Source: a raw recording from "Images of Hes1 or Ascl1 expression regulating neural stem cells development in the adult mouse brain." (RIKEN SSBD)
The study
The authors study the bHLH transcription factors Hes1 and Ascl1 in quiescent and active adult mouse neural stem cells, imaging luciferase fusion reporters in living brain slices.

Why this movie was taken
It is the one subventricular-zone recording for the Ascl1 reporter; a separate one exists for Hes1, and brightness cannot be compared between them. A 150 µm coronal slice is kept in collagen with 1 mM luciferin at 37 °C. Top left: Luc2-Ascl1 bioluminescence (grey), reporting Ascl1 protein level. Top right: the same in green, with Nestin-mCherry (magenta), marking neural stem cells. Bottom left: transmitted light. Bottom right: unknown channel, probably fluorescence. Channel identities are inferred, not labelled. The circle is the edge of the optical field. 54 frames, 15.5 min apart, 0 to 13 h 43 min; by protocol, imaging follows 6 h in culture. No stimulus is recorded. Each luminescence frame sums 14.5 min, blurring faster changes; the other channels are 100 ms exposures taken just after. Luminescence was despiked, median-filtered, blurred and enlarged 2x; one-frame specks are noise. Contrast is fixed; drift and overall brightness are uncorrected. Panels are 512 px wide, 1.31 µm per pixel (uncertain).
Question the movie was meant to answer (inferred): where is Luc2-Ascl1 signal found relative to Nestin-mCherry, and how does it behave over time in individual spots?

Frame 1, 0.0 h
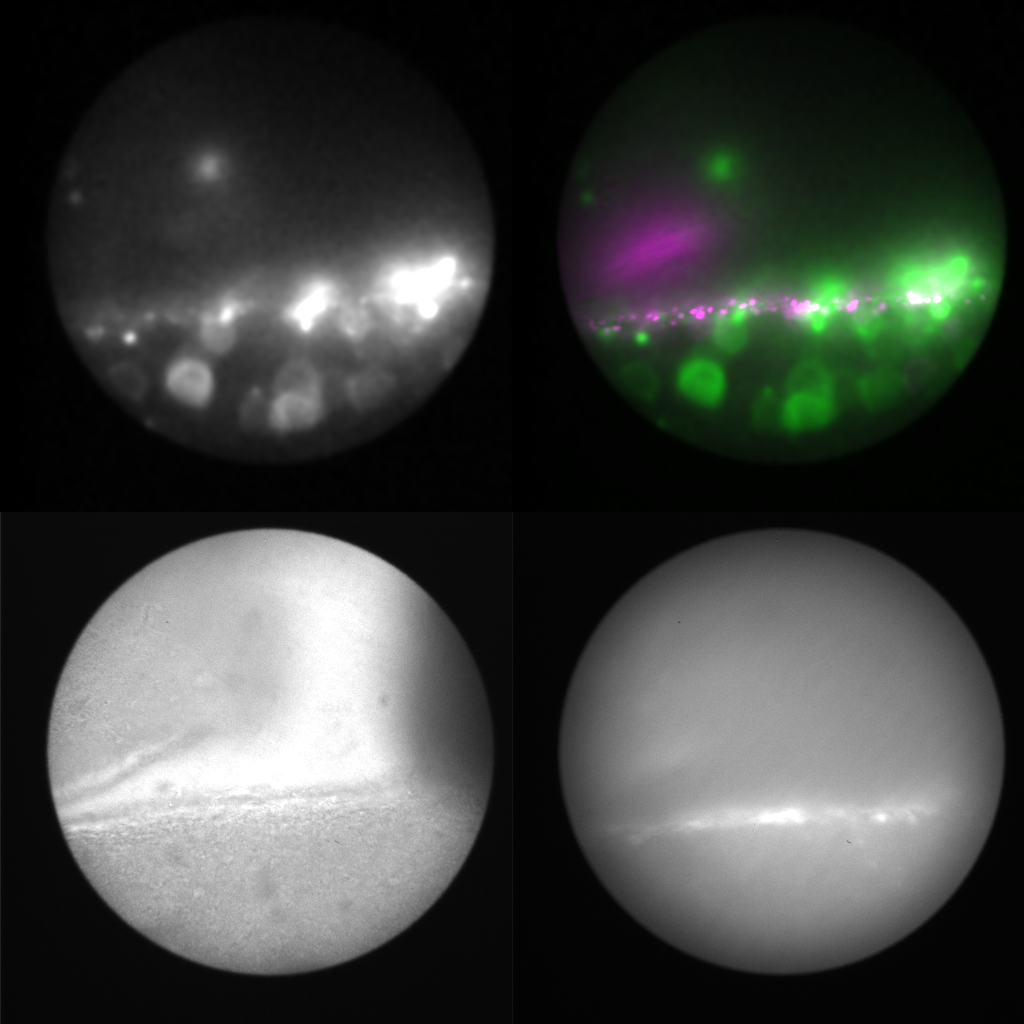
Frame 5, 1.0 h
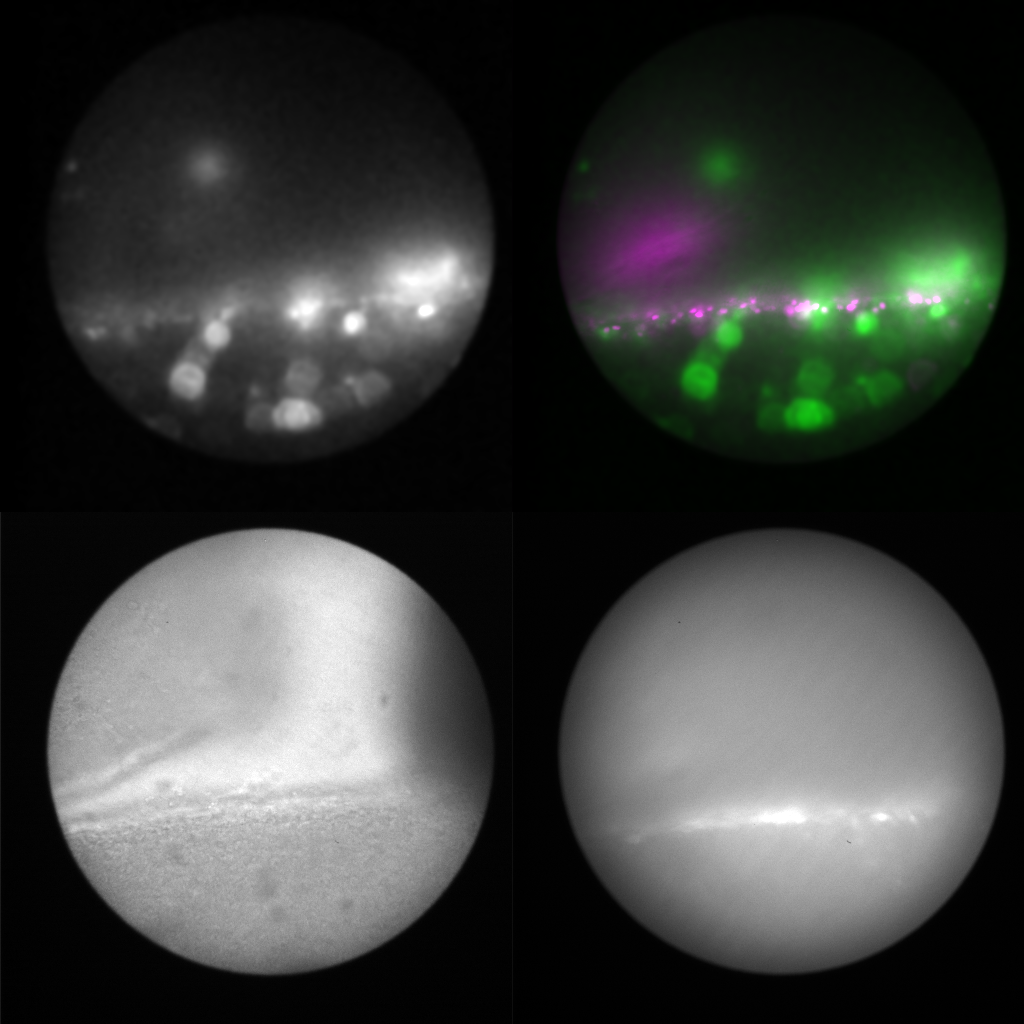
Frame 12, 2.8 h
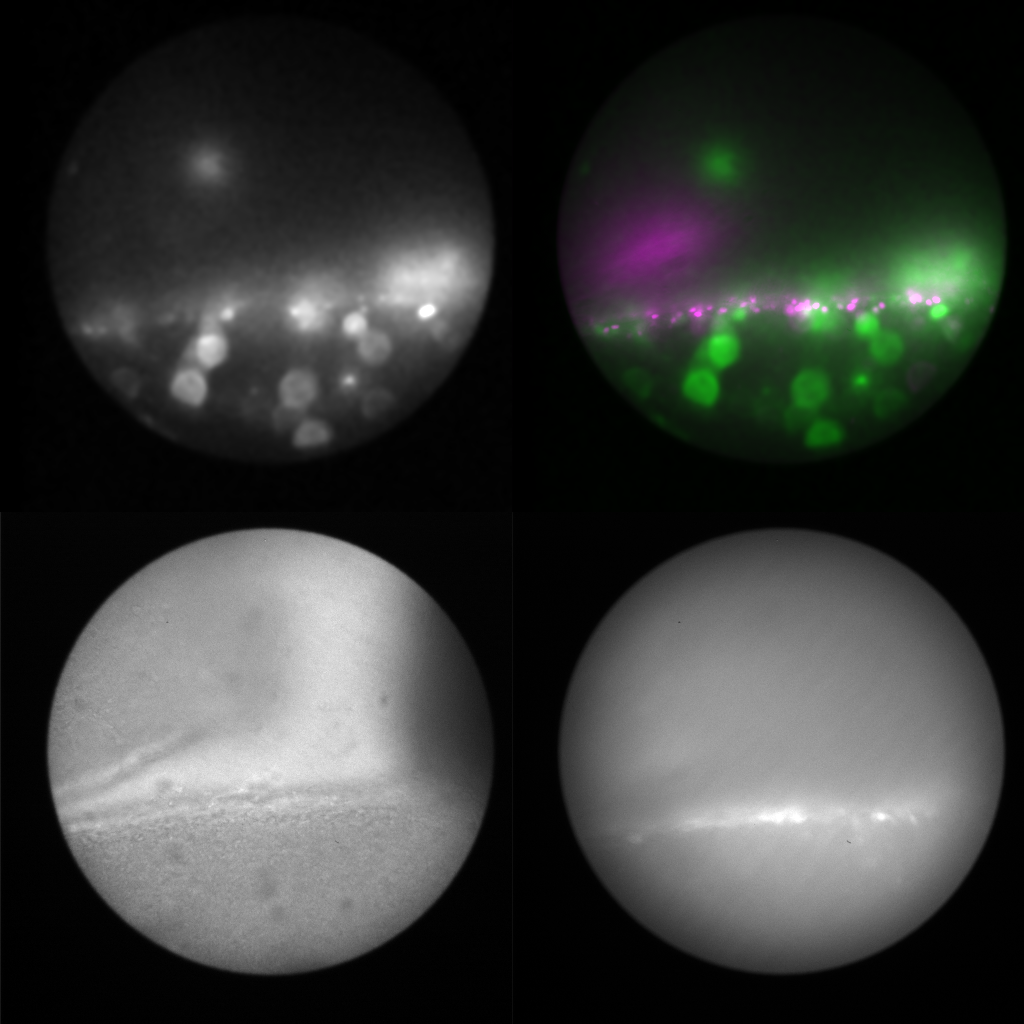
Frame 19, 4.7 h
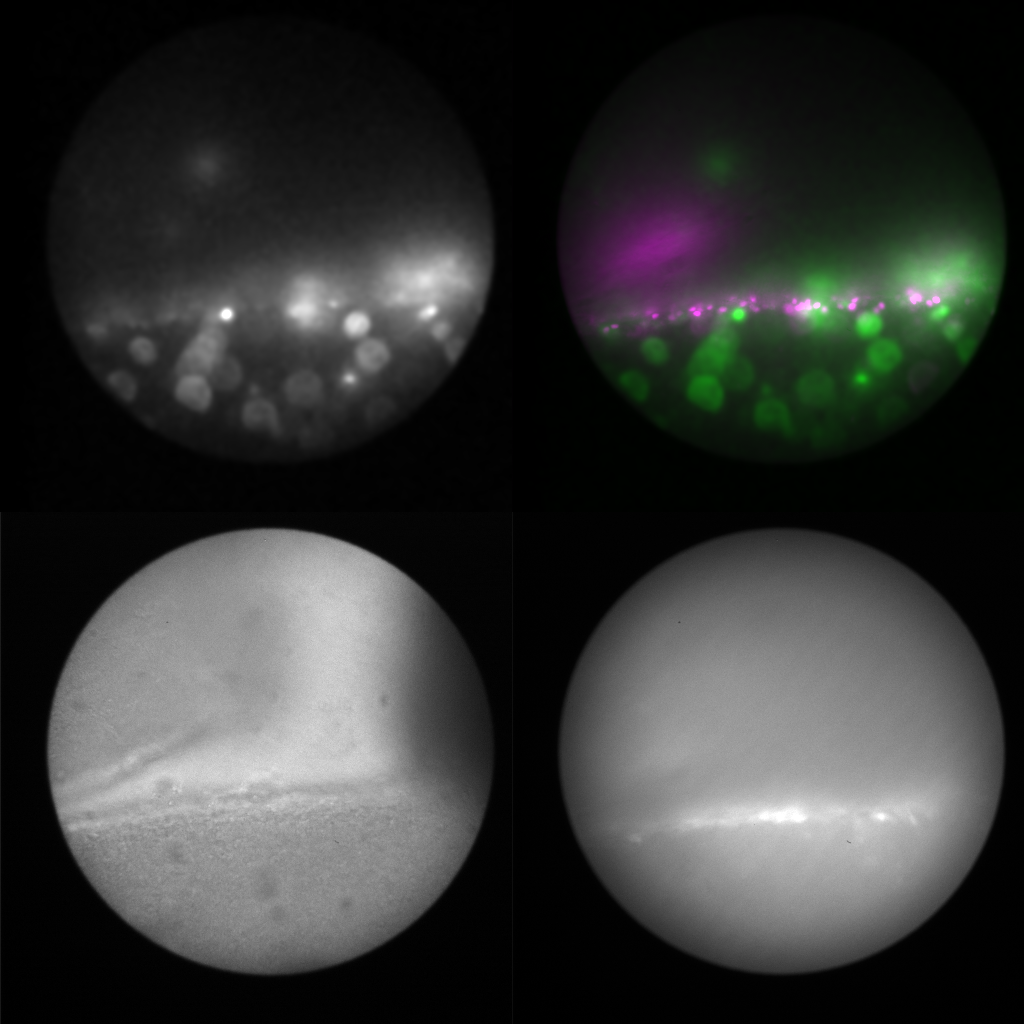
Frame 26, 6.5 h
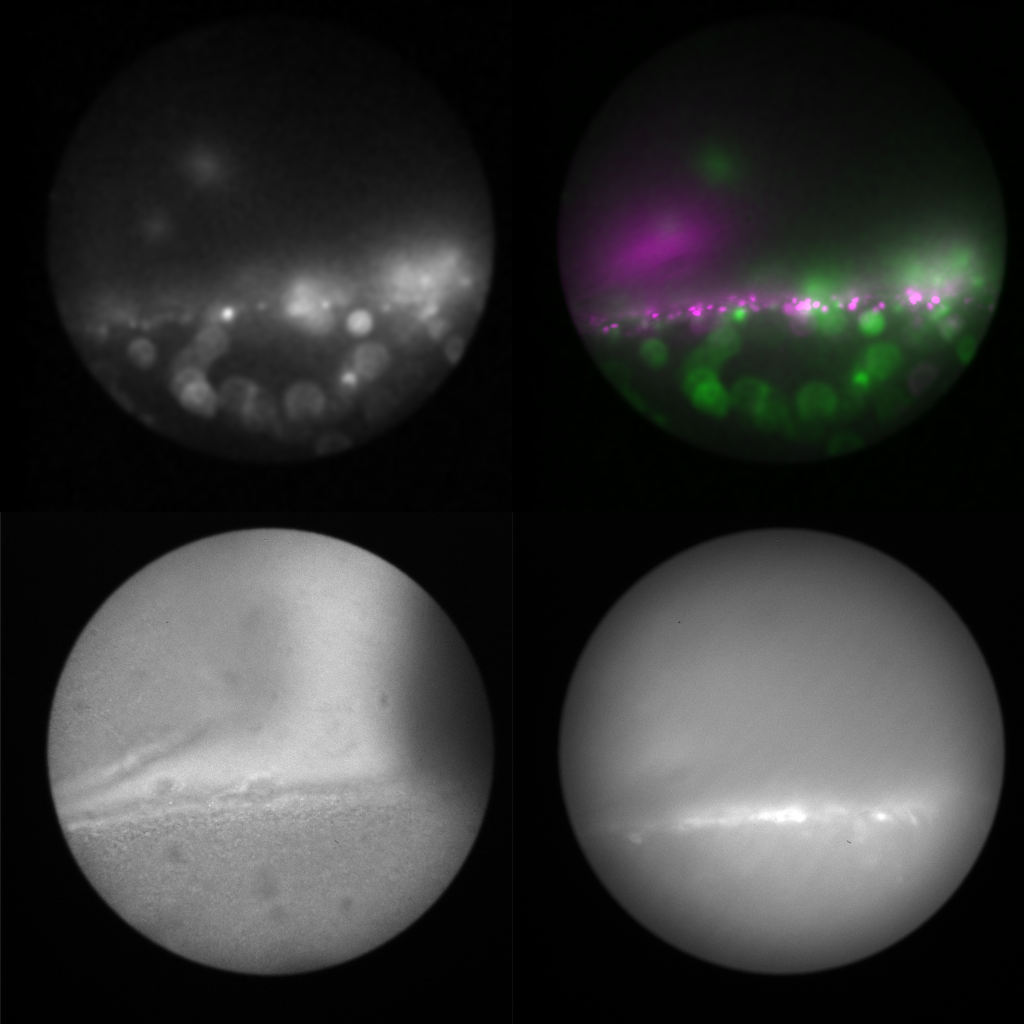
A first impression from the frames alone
One Luc2-Ascl1 source pulses repeatedly in place. In the frames and earlier measurements, this source peaks near 0.8, 3.1, 5.2 and 10.7 h, with dips of about 40% and 25% between the first three peaks. It stays in place at a width near 30 µm while the haze around it declines smoothly. In other work, Ascl1 oscillates over about 2-3 h in cultured neural stem cells, and its protein is short-lived. The inference is that Ascl1 is degraded and resynthesised in a cell or small group within adult tissue. The first peak is partly saturated and overlaps early settling.

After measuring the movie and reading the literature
One Ascl1 light source fluctuates repeatedly in place
In a living slice of adult mouse brain, one glowing spot reporting the stem-cell protein Ascl1 dimmed and re-brightened three times in about 14 hours while nearby tissue light mostly faded smoothly, which fits the already known up-and-down behaviour of this protein, although neither the cause nor a regular rhythm is shown.

No constitutive-luciferase control, raw luminescence or second movie is available, so the cause of this light change was not tested. The fluctuation itself is real in one source of one slice; a rhythm is not shown.

Ascl1 drives adult neural stem cells out of quiescence and is short-lived, so its level can swing within hours. The first reader proposed that one compact Luc2-Ascl1 source below the Nestin row pulses in place.

Background-subtracted light peaks at 0.8, 2.9, 5.2 and 10.6 h. From frame 7, all three troughs are followed by a rise of at least 1.25 times: 1.33, 1.57 and 1.29. An artificial smoothly fading disc showed no such rise at 11 of 12 sites and one of 1.33 at a crowded site, so only the 1.57 rise exceeds the worst false one. The early dips are visible in the unsubtracted core, and the field, haze and wall cluster do not follow the source. Six neighbouring sources also triggered the rise measure, but they move, appear or overlap, so I do not count them either way.

Focus is the main worry. As the first peak rises, the disc shrinks from 15.4 to 9.8 px, fitted flux shows no peak and pixels clip; yet a wide aperture rises from 39k to 55k and then falls to 26k. The fall is well supported, the rise is not. Width against brightness gives +0.43, -0.30 or -0.23 depending on method, so focus is not cleanly excluded. Against it, wide-aperture light changes in later swings, and the disc changes largely as one centred unit after frame 9. The widefield image projects depth, so overlapping cells remain possible. The source creeps about 8 px.

The simplest reading, inferred, is that Ascl1 falls and is remade in one cell or tight group. Cell-specific luciferase chemistry would look the same. A small mCherry excess leaves its Nestin status open.

Intervals are about 2.1, 2.3 and 5.4 h. An oscillating model is favoured at p 0.11, 0.053 or 0.0035 by measure, with periods of 4.8-6.2 h, not 2-3 h.

The biology is not new. Ascl1 seems to oscillate at 2-3 h in cultured neural stem cells (PMC4523821), and a review credits the apparent source paper with oscillatory Ascl1 in activated adult stem cells (PMC12546922). That paper could not be opened. Only the irregular spacing in one source is left as new.

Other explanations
1. Focus or depth change. Rise of the first peak: about 50%; radius shrinks as the core brightens, but a 20 px aperture also rises from f2 to f4. Later swings: about 10%; large apertures change too (35k, 27k, 47k, 12k, 36k at f11, f16, f20, f35, f42), though the width correlation is method-dependent.
2. Two or more overlapping cells at similar depth with independent changes (about 15%). For: several components in f1-5 and a persistent diagonal stripe. Against: later axis ratios 1.01-1.06 and difference centroids within 1.4 px.
3. Cell-specific luciferase chemistry (ATP, oxygen, luciferin) rather than Ascl1 level (about 10%). Untested; a tissue-wide change is disfavoured by the smooth field.
4. Background or brightening neighbours (about 5%). One crowded injected site did give a false 1.33x rise; but the raw core itself falls during the second dip while the lower-right neighbour brightens.
5. True periodic oscillator rather than irregular pulses: not decidable from three or four peaks.

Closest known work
Nearest opened: PMC12546922 (passages), a review attributing oscillatory Ascl1 in activated adult neural stem cells to Sueda et al. 2019. Same protein and setting; it does not describe this source. Left as new: only the irregular spacing (about 2.1, 2.3, 5.4 h) of one source.
PMC4523821 (opened, passages): review; Venus-Ascl1 in cultured NSCs seems to oscillate at 2-3 h, and luciferase fusions show clearer swings. Same protein; culture, not adult tissue.
PMC6597611 (abstract only): HES5 in embryonic spinal cord shows periodic and aperiodic fluctuations. Different protein and tissue.
PMC8144840 (abstract only): HES5 microclusters of 4-6 cells with correlated dynamics ex vivo; relevant if this source is a group.
PMC6805120 (abstract only): Ascl1 protein elimination in quiescent adult hippocampal NSCs; the abstract does not mention pulsing.

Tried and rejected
- Whole-field, haze or wall-cluster modulation: low correlations.
- Stage drift: transmitted light 0.1 px, mCherry about 2 px and gradual.
- Exact duplicate consecutive frames: none; frame-to-frame differences are all above 1 grey level.
- Background artefact: dips persist in the raw core and with three background choices; 11 of 12 injected sites give no false rise.
- Projection, averaging, excerpting: each frame sums 14.5 min and was median-filtered and blurred. This can hide faster changes but should not create swings over several frames (inference). Depth is projected in a widefield image, so overlapping cells could. The whole file was used, so no excerpting; clipping affects f3-5.
- Other sources as replicates: the same rise measure fires in 6 of 6 (spot A, spot C, E, disc B, disc L, disc D), but centres wander up to 16 px and some rises are cells appearing or fit jumps, e.g. 8.87x (also). Not counted as pulsing; it also means the measure alone is not specific among moving neighbours.
- My earlier view that the first peak is only refocusing, and that the source lacks mCherry: both weakened by a check.
- Fixed 2-3 h rhythm: not established.

